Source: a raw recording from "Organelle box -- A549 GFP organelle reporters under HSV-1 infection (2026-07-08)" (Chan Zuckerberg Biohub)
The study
Live A549 human lung adenocarcinoma cells, each well carrying one GFP-tagged organelle marker (SEC61B, TOMM20, TOMM70, PEX3 or ATP1B3), are left uninfected or given mCherry-tagged herpes simplex virus 1 (HSV-1) at MOI 3, and imaged on a spinning-disk confocal.

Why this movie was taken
It is one of 21 infected fields (wells B5, C5) with the ATP1B3 marker; 14 uninfected fields (wells A5, D5) are the control. It was not chosen for what it shows. Four panels of one field: top left, ATP1B3-GFP (plasma membrane marker), a maximum projection that may not span the cells' whole depth; top right, label-free phase reconstructed from brightfield; bottom left, viral mCherry, which fills infected cells; bottom right, Hoechst (DNA). The last three are single planes. Seven frames, at 0, 3, 6, 9, 12, 15 and 18 h after virus was added; 0.351 µm per pixel. Cells can move, divide or detach unseen between frames. Fluorescence is shown at fixed contrast with gamma 0.7, and the brightest parts can saturate. Bleaching, drift and focus are not corrected. Fields of one well may overlap and are not independent replicates.

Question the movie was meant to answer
Do the plasma membrane marker, cell shape, viral signal and nuclei change over 18 h after virus is added, and if so when and in which cells?

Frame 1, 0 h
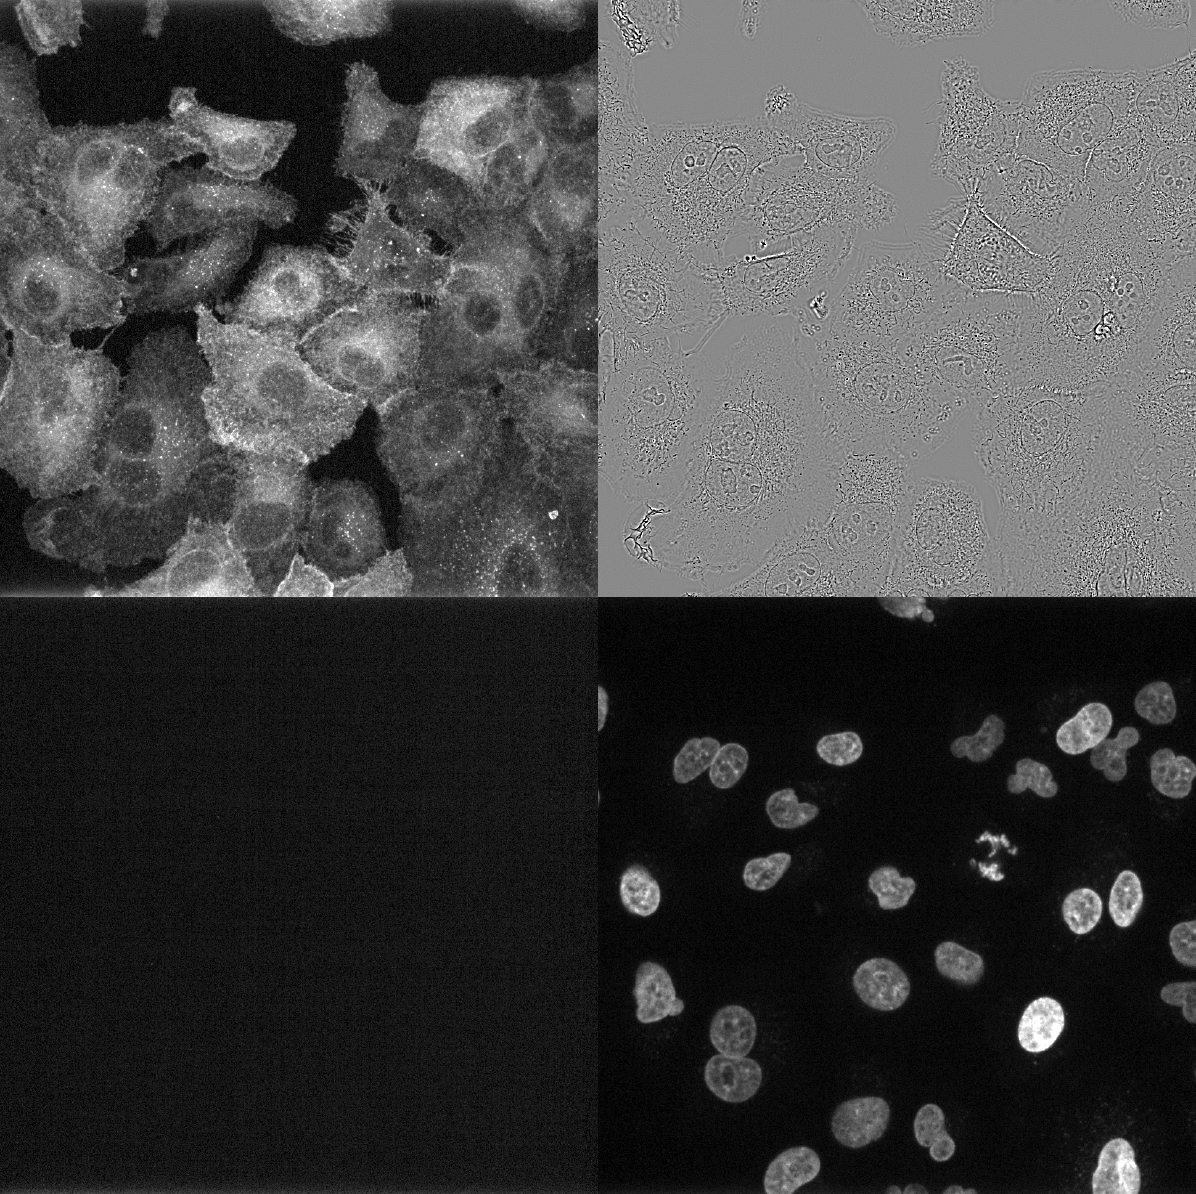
These A549 lung epithelial cells form a spread, patchy sheet. ATP1B3 is the beta-3 subunit of the Na,K-ATPase: it is made in the ER, pairs with the catalytic alpha subunit and travels to the plasma membrane, where the pump exports sodium and imports potassium. Here the marker covers the flat cell surfaces and brightens at spiky margins and some cell contacts; puncta beside nuclei are probably endosomal or secretory compartments, and faint nuclear rims suggest a pool in the ER. Its level varies from cell to cell.

HSV-1 enters by membrane fusion, sends its DNA into the nucleus and replicates there; in other cells this marginates host chromatin and collapses the cytoskeleton and adhesion. The experiment asks whether the surface marker, shape and nuclei follow that course. At MOI 3, Poisson statistics predict about 95% of cells receive virus, though not in synchrony.

At 0 h no cell shows viral mCherry, as expected before viral gene expression. Cells are well spread with textured interphase nuclei and clear nucleoli; several nuclei are lobed or paired, so irregular shape predates infection. One cell is in mitosis, with condensed, scattered chromosomes and a drawn-in body tethered by retraction fibres, so the culture is still cycling.

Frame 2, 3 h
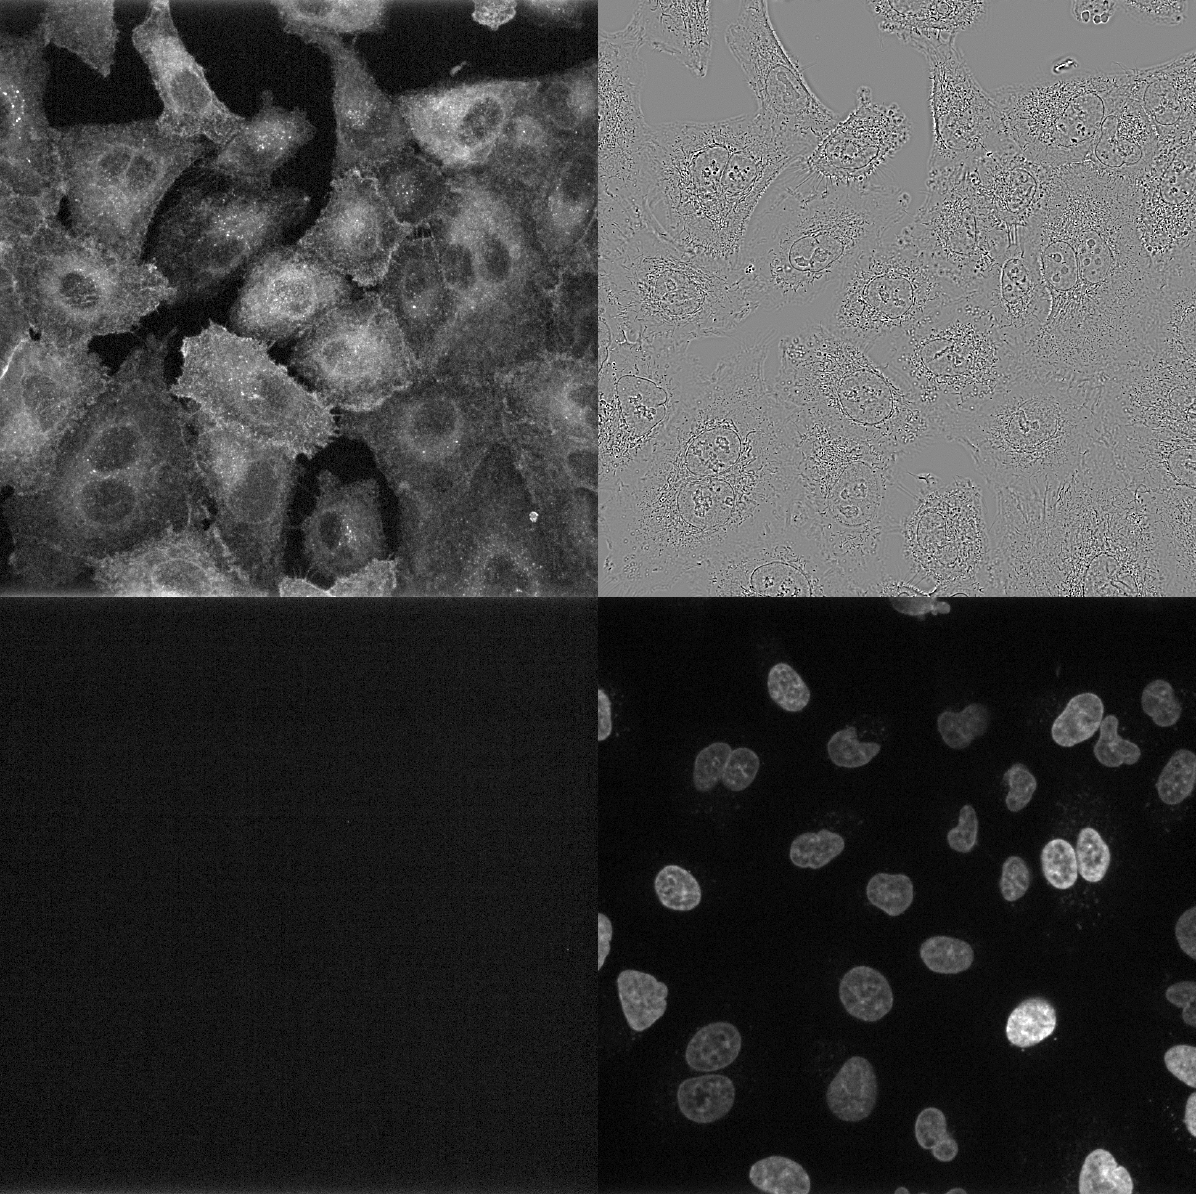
The cells still behave as an uninfected, crawling, dividing sheet. The mitotic cell has probably finished division: its condensed chromosomes are gone, and two small, dim interphase nuclei lie near its former place in separate, respreading cells, as expected for daughters with half the DNA, though the division itself fell between frames. Three neighbouring cells at the gap have apparently crawled toward it, one carrying its notched nucleus along, so adhesion and actin-driven migration still work.

No cell shows viral mCherry above background. In other cells HSV-1 reaches the nucleus and starts immediate-early transcription within a few hours, so infection may be under way but invisible, since the reporter must still be expressed, mature and accumulate; delayed entry is also possible.

Nuclei keep their textured chromatin and nucleoli, without margination. ATP1B3 still marks spiky cell edges and perinuclear puncta, giving no clear sign that surface trafficking has been disturbed.

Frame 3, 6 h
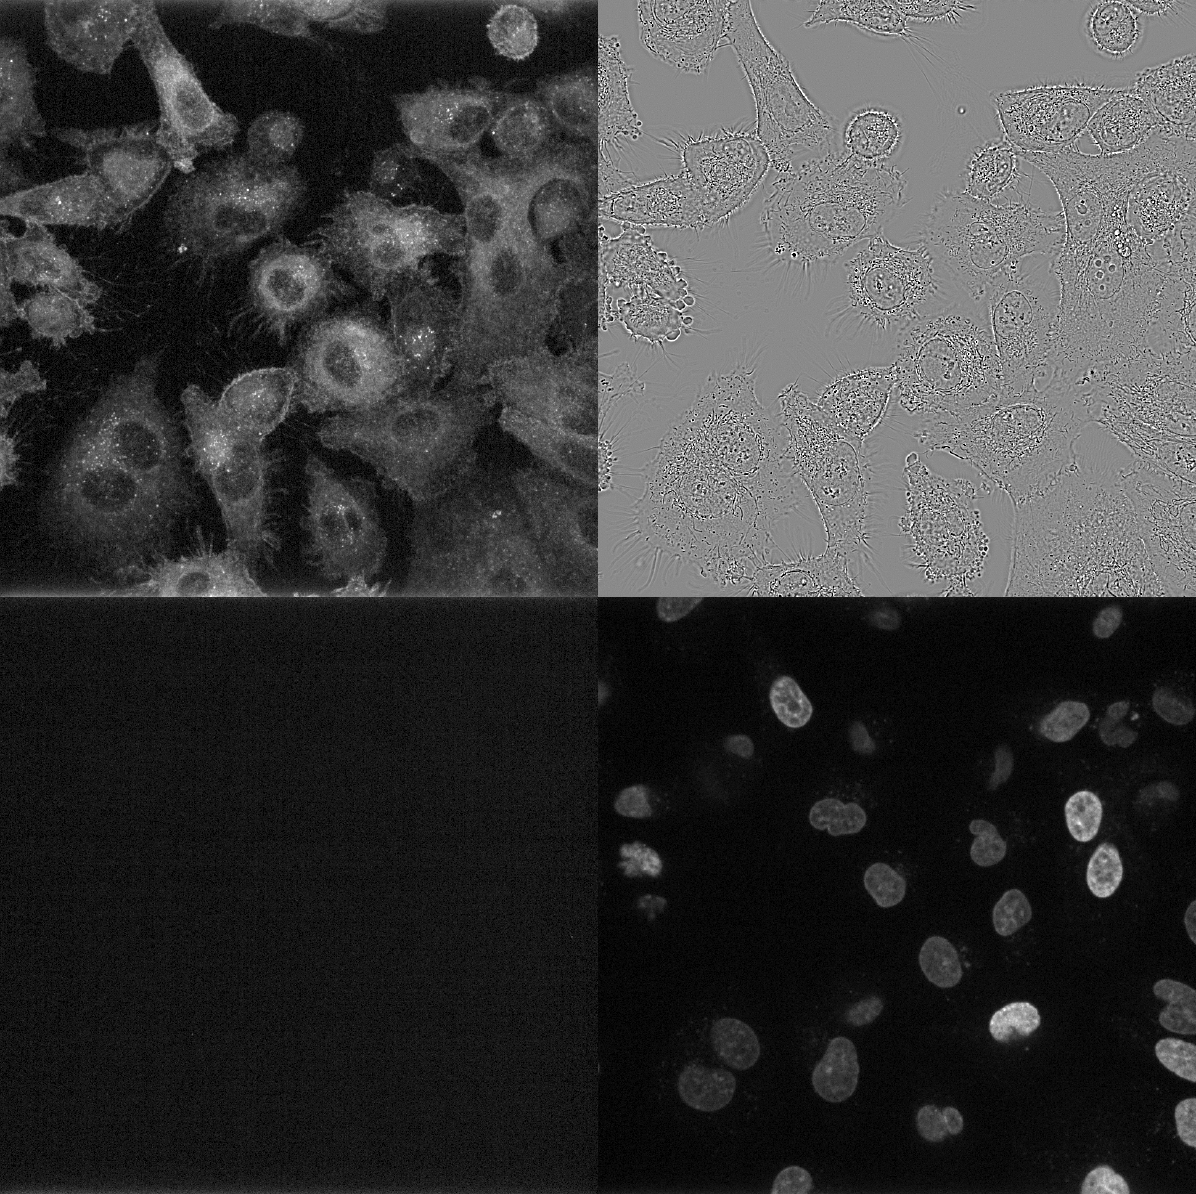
The sheet is losing its spread form: many cells have pulled in their margins, opening wide gaps and leaving long, ATP1B3-positive retraction fibres where membrane remains attached to the substrate. Retraction now outpaces re-spreading, probably through contractility, weakened adhesions or both. It is uneven: some cells are nearly spherical, while others, mainly toward the right, stay broad. The strongly marked cell that was spiky at 0–3 h has become compact, and its nucleus looks smaller and dimmer, partly perhaps because it rose out of the single Hoechst plane.

At the left edge, where one spread cell lay, two small blebbing bodies sit side by side, each with a clumped chromatin mass; division is the simplest explanation, though early death is possible. Most other nuclei keep their texture, without clear general margination.

Still no cell shows viral mCherry. Uninfected fields at this time are still spreading and closing their gaps, so exposure to virus explains the retraction better than general culture or imaging stress, and it precedes detectable reporter. ATP1B3 persists at edges but is already dimmer, at about 60% of its starting level against roughly 75–90% in uninfected fields. Perinuclear puncta stand out more in some cells, probably from thickening or internalisation.

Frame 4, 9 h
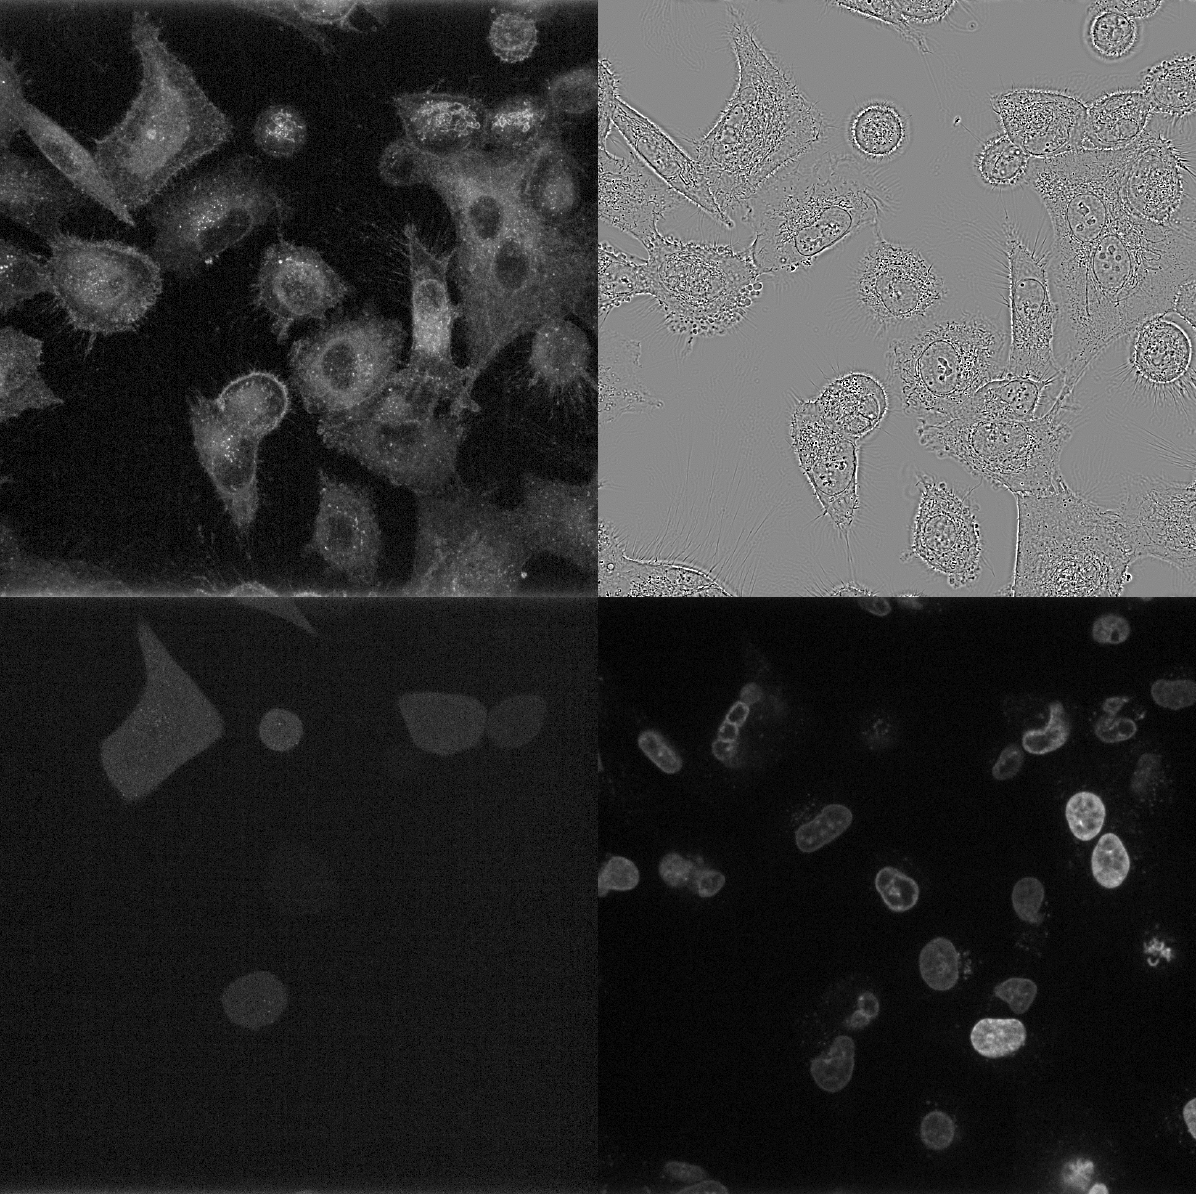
HSV-1 gene expression becomes visible, and nuclei reorganise in the same cells. Viral mCherry now fills about six cells and is barely detectable in two more, the central cell and a small round neighbour of the upper-right pair. In that pair, one nucleus changed from textured to a bright crescent around a Hoechst-poor space. The rounded cell with a bright ATP1B3 margin and the central cell likewise gained chromatin rims around hollow interiors, and the angular positive cell holds a chain of hollow nuclear lobes. This fits viral replication compartments pushing host chromatin outward, as shown in other cells (PMC6832731), though viral DNA itself is unlabelled.

Some mCherry-negative nuclei also have thinner rims, so remodelling may precede detectable reporter. Others keep dense texture, and one negative cell on the right has rounded with condensed chromosomes, probably in mitosis.

Retraction continues while uninfected fields fill in, and the large binucleate cell at lower left appears to have withdrawn to the field's lower edge. ATP1B3 forms coarse, convoluted patches in the upper-right pair and the small round cell, suggesting remodelled secretory or endocytic membranes or surface folding. The spread, angular positive cell lacks them. Cell by cell, shape tracks reporter poorly: that round cell had rounded before showing mCherry, while another round cell remains negative.

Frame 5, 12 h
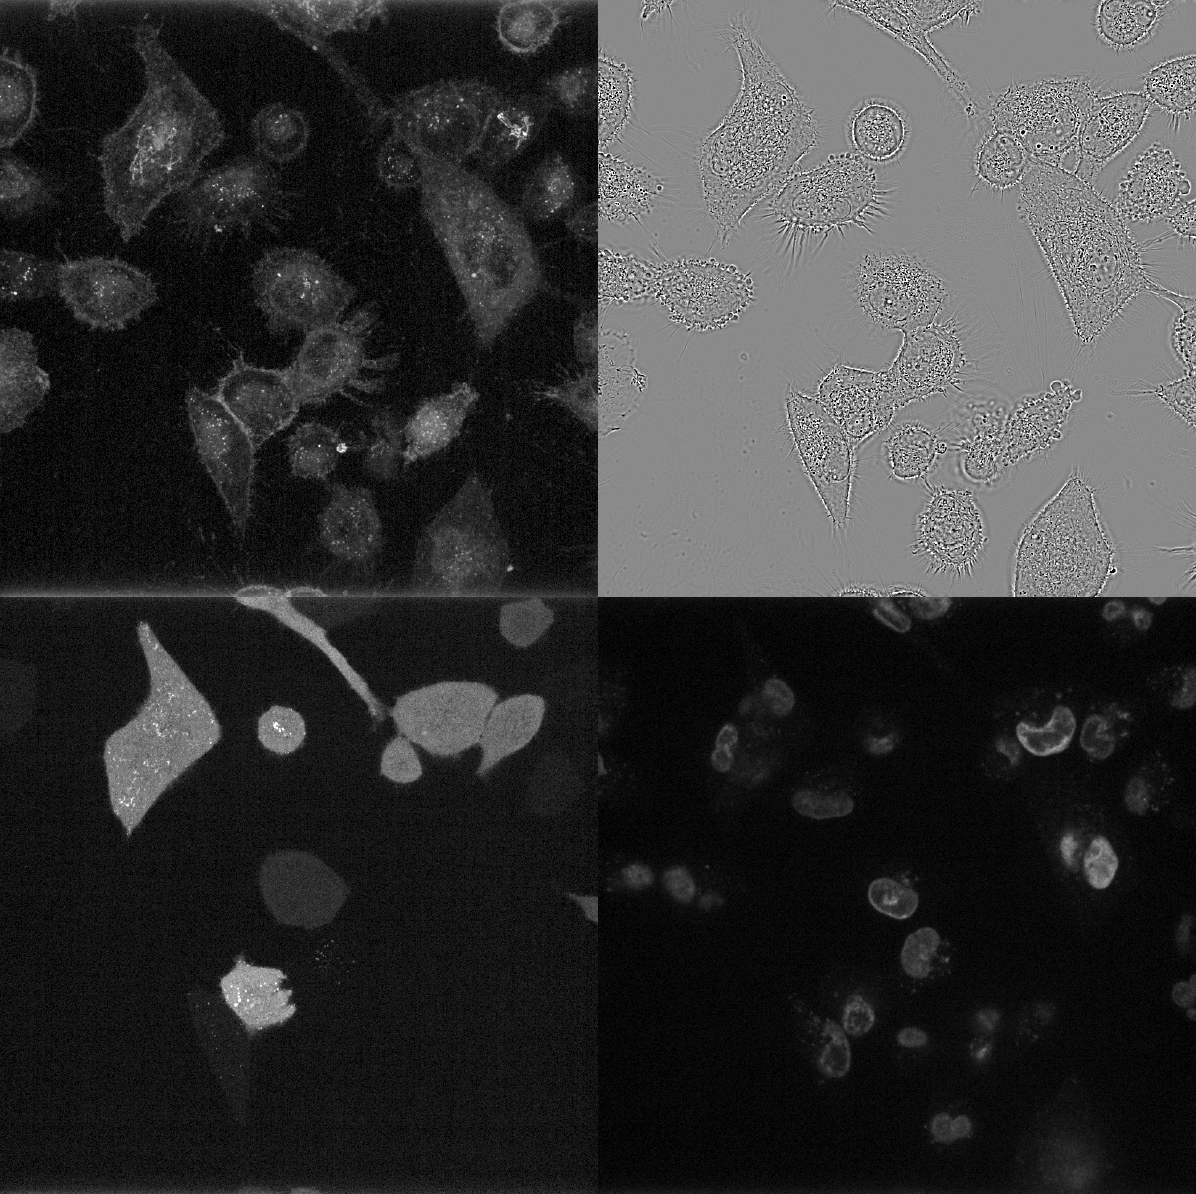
Viral gene expression is rising within infected cells and appearing in more of them: mCherry is three to nine times brighter in the earlier positives and now clear in about ten cells, including the small round neighbour of the upper-right pair, with several more faint. Puncta inside the angular and brightest cells could be viral assemblies or lysosomal reporter; a spiky cell touching the brightest has puncta almost without diffuse signal, possibly material taken up from it. The crescent of host chromatin persists, and the tapered cell beside the brightest has a hollowing nucleus with only faint mCherry.

The ATP1B3 patches are asynchronous. The angular cell has gained a convoluted perinuclear patch, the small round cell and one of the pair have largely lost theirs, and the other of the pair keeps its patch; this favours membrane remodelling over folding from rounding. ATP1B3 overall is at about 40% of its starting level, against roughly 70–90% in uninfected fields, so bleaching alone does not explain the loss. Reduced synthesis through host shutoff, or faster removal, could.

Shape still does not follow reporter. The brightest cell has re-spread and built ATP1B3-rich contacts, whereas an mCherry-negative group nearby has collapsed into small, blebbing cells with shrunken nuclei; a large bright nucleus there is replaced by two small masses. That group may be dying from stalled infection, since HSV-1 triggers and later blocks apoptosis in other cells (PMC6518028), or a division may contribute. The broad negative cells on the right have only retracted.

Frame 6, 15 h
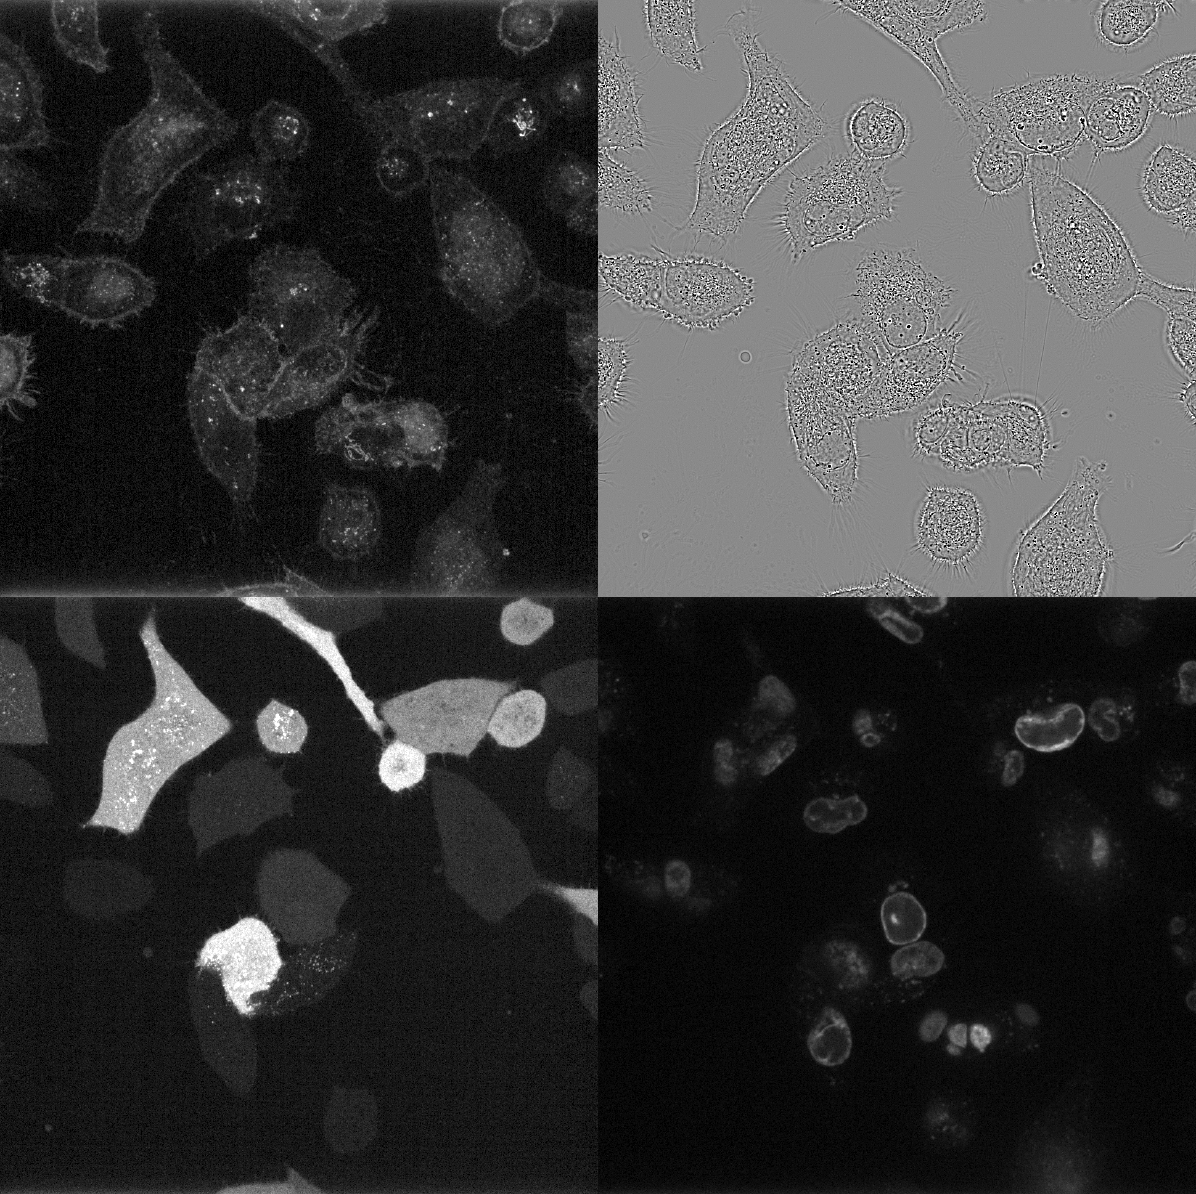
Viral expression has spread to a second, late group of cells. Faint, diffuse mCherry now fills the spiky cell below the small round one, the large elongated cell on the right, the round cell near the bottom and several cells toward the left, including the oval cell that had blebbed at the left edge. The small round neighbour of the upper-right pair brightens steeply. Slow first-round infection or early cell-to-cell spread could explain the late group; onset within one inoculation can differ by more than 3 h between cells (PMC5671993).

Nuclear remodelling continues: the spiky cell's textured nucleus now has a clear rim and pale interior as its mCherry appears, and the central cell's hollow nucleus has enlarged, consistent with expanding replication compartments. The tapered cell's nucleus is strongly hollow although its mCherry stays faint, so reporter level is a poor guide to nuclear stage. The punctate cell beside the brightest has more puncta and only slight diffuse signal, still compatible with uptake from its neighbour.

The angular cell's ATP1B3 patch has largely dispersed while the spiky cell's perinuclear clusters coarsen and bright puncta return in the small round cell; one of the upper-right pair keeps its compact patch. The marker's rearrangement is therefore asynchronous and not always transient. The collapsed negative group has gathered into a compact cluster but keeps small, condensed nuclei.

